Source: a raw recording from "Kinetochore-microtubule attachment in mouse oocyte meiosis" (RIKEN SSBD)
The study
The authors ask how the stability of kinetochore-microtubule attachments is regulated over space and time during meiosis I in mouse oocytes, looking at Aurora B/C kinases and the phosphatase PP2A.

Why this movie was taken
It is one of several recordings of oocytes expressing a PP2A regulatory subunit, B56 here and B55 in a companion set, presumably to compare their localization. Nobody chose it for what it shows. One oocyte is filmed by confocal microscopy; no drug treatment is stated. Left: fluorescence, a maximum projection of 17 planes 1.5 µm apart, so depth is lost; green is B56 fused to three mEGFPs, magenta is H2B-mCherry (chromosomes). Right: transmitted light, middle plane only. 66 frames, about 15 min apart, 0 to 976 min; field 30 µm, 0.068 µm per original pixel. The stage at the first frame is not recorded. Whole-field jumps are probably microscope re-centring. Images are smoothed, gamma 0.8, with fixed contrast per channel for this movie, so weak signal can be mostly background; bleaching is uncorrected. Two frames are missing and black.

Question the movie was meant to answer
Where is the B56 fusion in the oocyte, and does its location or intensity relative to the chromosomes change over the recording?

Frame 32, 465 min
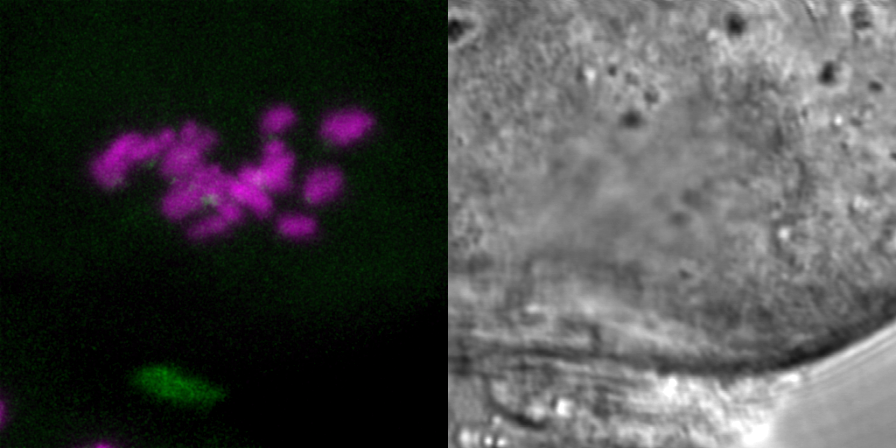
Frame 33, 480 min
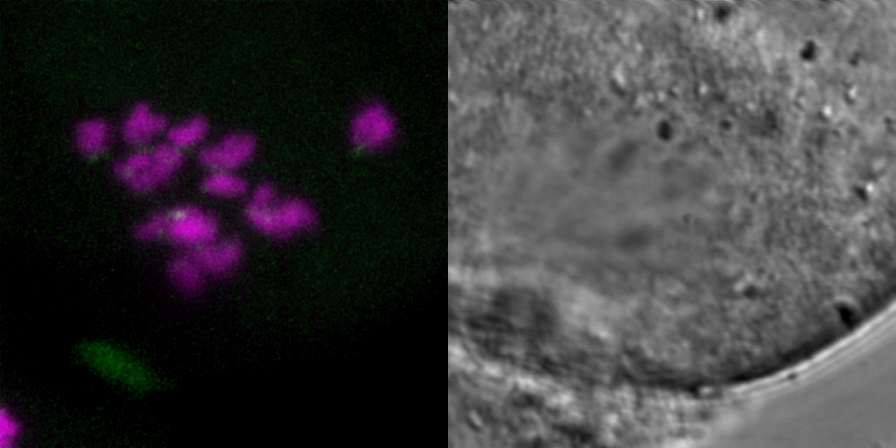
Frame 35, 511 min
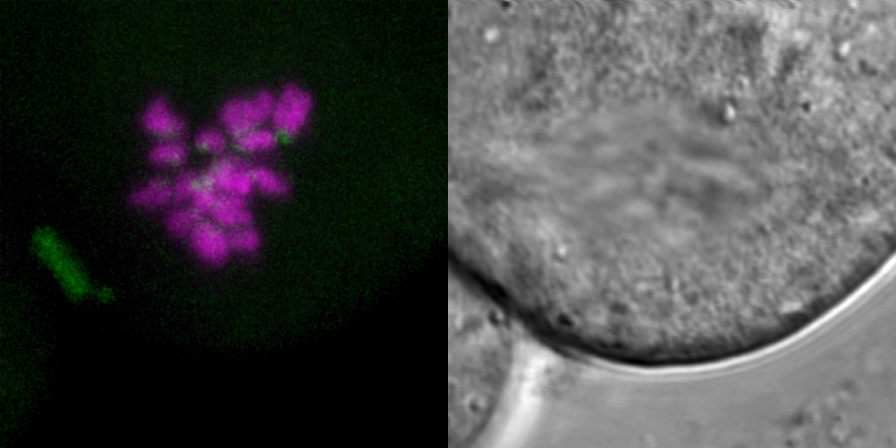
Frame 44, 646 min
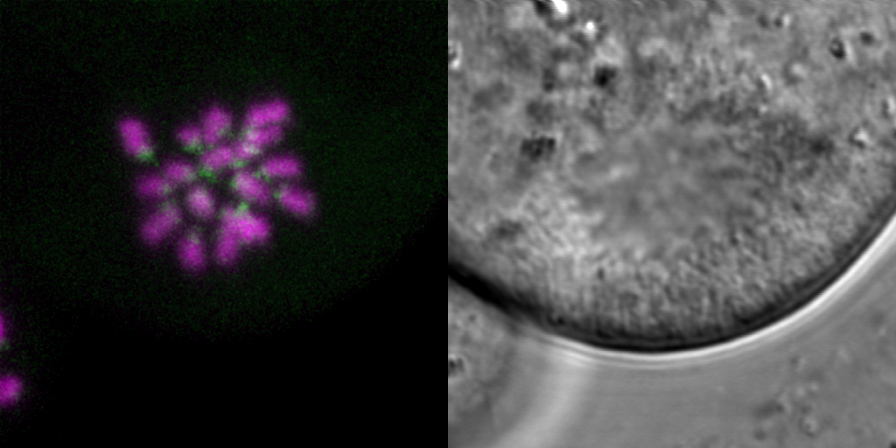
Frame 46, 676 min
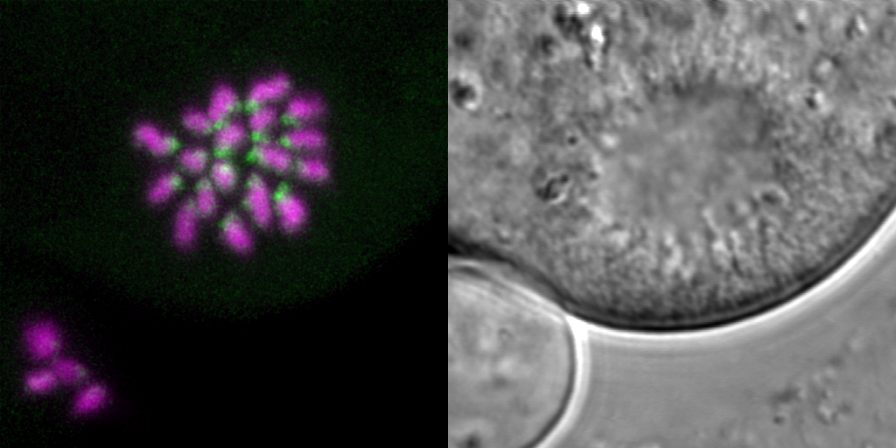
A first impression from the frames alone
Chromosomal B56 in meiosis II rises for hours during apparent metaphase arrest, far beyond the meiosis I peak. Frames and notes: B56 foci return at about 450 min, before chromosomes are fully separate. They exceed the metaphase I level by 646 min and reach roughly six times it, while diffuse B56 does not grow and H2B-mCherry only about doubles. In meiosis I, foci appeared later and fell at anaphase. Known: BubR1-bound B56 usually falls once kinetochores are stably attached, so a rise on an aligned plate is not the simple expectation. Inference: a different recruiter, such as shugoshin or RepoMan, or progressive loading during arrest, may dominate in meiosis II. Continued translation of injected mRNA is the main alternative. Three other B56 oocytes show the rise, so viewing angle is not the cause.

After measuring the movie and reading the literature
Phosphatase subunit coats egg chromosomes over hours
In four of four filmed mouse eggs in the second meiotic division, an injected fluorescent phosphatase subunit (B56) built up on the chromosomes for hours to two to five times its first-division peak, increasingly over their whole length; whether the cell stage or simply more injected protein causes this was not tested.

What these movies cannot decide comes first: no total-protein measurement, translation block or endogenous staining exists here, so the cause of the rise is untested.

PP2A-B56 has two well-described jobs in mouse oocytes: it stabilises microtubule attachment at kinetochores through BubR1, and protects centromeric cohesin through Sgo2. The movie follows injected 3mEGFP-B56 into meiosis II, apparently in metaphase arrest.

The rise is real in the pixels. In meiosis I, B56 appears as points at the tips of stretched bivalents and then falls close to zero on telophase chromatin. It returns from about 450 min, passes the meiosis I peak near 511 min, and keeps climbing. In 4 of 4 B56 oocytes the late level exceeds the meiosis I peak, by 5.4, 3.4, 4.0 and 2.1 times.

Two parts of the first reader's description need correcting. The rise is not mainly one of foci: spot contrast grows 1.3 to 2 times, while a coat along the arms grows several-fold in 4 of 4 oocytes and takes on the chromosome's shape. And diffuse signal is not constant: local background grows 1.4 to 2.2 times in all four. Bleed-through is unlikely: the reddest frames show almost no green, and two B55 oocytes show no comparable rise, though one drifts up slightly. Maximum projection hides weak signal, so the fold changes of the arm coat are probably overstated.

Why it rises is open. A stage component is suggested by the reset at anaphase, a slope two to three times steeper in meiosis II in 3 of 4 oocytes, and a return 8 to 10 frames after anaphase in the same three. The fourth, L6, goes against it: earliest anaphase, latest return, no steeper slope. Re-recruitment with Sgo2, stated to return at high levels in meiosis II, could account for the centromeric part. Rising background and rising H2B in three oocytes fit continued build-up of injected fusion, which could fill weaker chromatin sites and so make the coat without new biology. I put the mixed account at about 45% and build-up alone at about 40%.

The nearest paper opened is PMC12436617, which describes the loss and return of Sgo2. What is left as new is an hours-long, chromosome-wide rise of B56 fusion; the searches found no report of it, but the source paper and Figure S3A could not be read, and one ageing study finds endogenous PP2A falling. Staining of endogenous B56 and Sgo2 in early and late metaphase II, and injection at metaphase II, would decide it.

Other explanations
(a) Accumulating fusion protein only, after the reset at anaphase (about 40%). For: hours-long near-linear rise, background and H2B also rise. Against: steeper slope in MII in 3 of 4 oocytes, and the change from tip points to arm coat; weaker sites filling late could give that change too.
(b) Genuine MII-specific recruiter, independent of dose (about 10%). For: reset and pattern change. Against: L6 timing, rising background, spread between oocytes, no endogenous measurement.
(c) In-vitro ageing of the arrested egg as a trigger (untested, overlaps with the others). One study finds endogenous PP2A falling and SGO2 rising over 6-12 h: consistent for SGO2, opposite for PP2A.
(d) Bleed-through, view angle, projection (about 5% as the whole cause). Telophase, B55 and four viewing angles argue against; but maximum projection affects the sizes (see tried and rejected).
(e) BubR1-driven recruitment alone does not by itself explain the arm coat (inference).

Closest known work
NEAREST OPENED: PMC12436617 (passages): states most endogenous Sgo2 is displaced from pericentromeres at MI exit and recruited again at high levels into MII. Same fall and return; differs in protein. Left as new: the hours-long rise of B56 fusion and the arm coat.
Yoshida et al. 2015 (not opened; abstract in a check, described in PMC7072534): by the dataset record the source of this recording; progressive kinetochore B56 recruitment in MI.
PMC7072534 (opened at passages), review: confirms the MI timer account; Sgo2 brings PP2A-B56 to centromeres. No MII time course in the passages.
PMC5612927 (opened at passages): states Sgo2-PP2A is still recruited to the centromere in MII. No growth over time.
PMC8013787 (opened at passages): shugoshin-PP2A and deprotection in MII; no B56 time course in the passages.
PMC8967304 (opened at passages): post-ovulatory ageing; PP2A falls, SGO2 rises. Direction for PP2A is opposite.
PMC6398977 (opened at passages): B56 isoforms divide between centromere (Sgo2) and kinetochore (BubR1) in HeLa; no arm coat in the passages.
PMC4598568 (abstract only): a Bub1 mutant spreads H2A-pT120 and Sgo along arms. A lead, not the same result.
PMC11291024 (opened at passages): PP2A at a distal telomeric locus in Peromyscus MI oocytes; other species, site and stage.

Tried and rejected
Bleed-through from H2B (rejected: telophase and MI chromatin, B55). View angle (rejected: four oocytes). Saturation as cause (rejected: the rise starts well below it). 'Foci' as main component (rejected in 4 of 4).
PROJECTION AND DISPLAY: a maximum projection of 17 noisy planes raises the background and hides weak signal, so arm signal in MI is probably under-measured and fold changes of weak signal, including 11.5x and the arm ratios, are exaggerated. Out-of-focus spots above or below an arm can add to the arm value; the chromatin-shaped coat in well-spread face-on dyads makes this unlikely as the whole cause, but no z-stack was available. Smoothing, clipped black level and saturation also limit ratios. No excerpting problem: the whole movie was measured except missing frames.
Polar body as a same-clock control: weak, since its cytoplasm is darker (0.004 against 0.04), identity is by position, and it was clear in one movie only. Clock against stage: 3 of 4 suggestive, L6 against. First combined script returned nothing, rerun as checks. L6 background is unstable (vacuole and cell edge in the ring). My first draft called cytoplasm flat; the four backgrounds do not support that.

